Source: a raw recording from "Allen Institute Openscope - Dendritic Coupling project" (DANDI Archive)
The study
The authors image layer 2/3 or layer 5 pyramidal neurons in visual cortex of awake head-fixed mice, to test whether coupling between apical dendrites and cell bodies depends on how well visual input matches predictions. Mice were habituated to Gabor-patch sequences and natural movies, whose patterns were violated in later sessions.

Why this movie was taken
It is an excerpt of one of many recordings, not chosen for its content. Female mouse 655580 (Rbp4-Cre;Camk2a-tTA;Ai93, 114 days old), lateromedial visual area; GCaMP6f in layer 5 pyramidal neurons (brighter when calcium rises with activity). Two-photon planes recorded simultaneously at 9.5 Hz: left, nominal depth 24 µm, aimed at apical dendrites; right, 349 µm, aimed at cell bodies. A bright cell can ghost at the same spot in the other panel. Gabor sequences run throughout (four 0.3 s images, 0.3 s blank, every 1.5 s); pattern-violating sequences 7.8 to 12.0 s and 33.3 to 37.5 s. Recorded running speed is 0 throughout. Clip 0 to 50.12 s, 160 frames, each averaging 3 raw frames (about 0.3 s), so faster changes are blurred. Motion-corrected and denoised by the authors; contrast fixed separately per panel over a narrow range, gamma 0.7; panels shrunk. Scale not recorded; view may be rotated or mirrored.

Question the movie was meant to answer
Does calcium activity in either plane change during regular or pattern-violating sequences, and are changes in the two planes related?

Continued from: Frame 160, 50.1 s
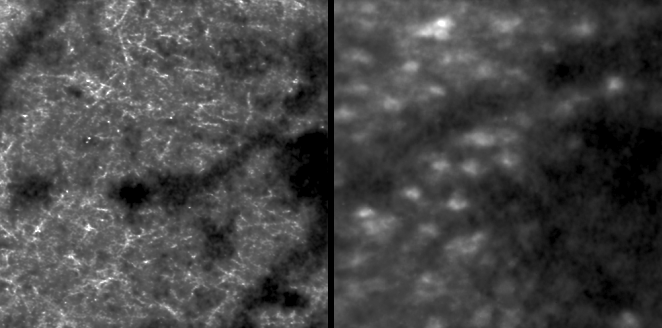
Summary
Layer 5 pyramidal neurons can link apical tufts in layer 1 to deeper somata through back-propagating and dendritic calcium spikes. GCaMP6f reports the resulting calcium. Here, activity was sparse against a mostly steady background. One central soma burst three times, peaking at 6.3, 17.3 and about 47.0 s. With its first burst, three tuft branches and a dim-side deep profile began to rise at 6.0 s and peaked at 6.3 s. A tuft branch flashed at 8.5 s. A tuft cluster flickered at 15.1 s and rose at 21.1 s; a laterally separate deep profile peaked at 21.4 s and burst again, to saturation, at 27.4 to 27.7 s. Another deep profile ramped slowly to 20.5 s. Two tuft segments and a deep profile rose weakly at 30.6 to 30.9 s. Several tuft branches and a faint deep profile rose and fell together, peaking at 39.4 s. Other tuft branches rose at 42.6, 44.1, 45.1 and 49.2 s. Most fast events cleared within about a second, probably through calcium extrusion and uptake. Slow, mixed changes in both planes probably reflect depth drift.

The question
The movie answers this partly. Calcium clearly changes in both planes during regular sequences. In the violation blocks (7.8 to 12.0 and 33.3 to 37.5 s) the only clear event is the tuft branch at 8.5 s, which began before the fourth, unexpected image was due; deep profiles brightened weakly at 10.7 and 36 to 37.5 s. With such rare events and only about 8 s of violation, this neither shows nor excludes an effect. Rises fall at varied points in the sequence and most sequences evoke nothing visible, so locking is not shown. The planes' relation is suggestive: tufts and one deep profile matched in onset, peak and decay at 39.4 s, and pairings were looser at 6.3, 21.1 and 30.6 s. The central bursts at 17.3 and 47.0 s had no tuft partner. In mouse V1 almost all layer 5 tuft events reach the soma, while about 40% of somatic events weaken before the tuft [PMC6974354]; this mixture fits that, but no dendrite here is traced to a soma.

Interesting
1. Separate tuft branches and a deep profile at the margin of the dim side shared their rise, peak and fall at 39.1 to 40.7 s. They may be one neuron's tuft and soma. The shared time course is clear; shared identity is moderately likely from a single event. Sparse labelling, volumetric tracing and faster imaging would test this.

2. The smaller of two touching deep profiles brightened at 21.4 and 27.4 s while its larger partner changed little. Adjacent layer 5 cells may receive different inputs or differ in excitability. I am fairly sure of the selective signal, less of the cause. Higher-resolution imaging with signal unmixing, then paired recordings, would test it.

3. The diffuse background of the two planes rises and falls almost in step (correlation about 0.9, no lag), and dark vessel regions share it. Two other recordings from this dataset show weaker versions. Out-of-focus activity or shared detection background may cause it, so plane averages could mimic coupling. The correlation is clear, the cause uncertain. Subtracting the signal over vessels, or recording with the screen off, would help decide.

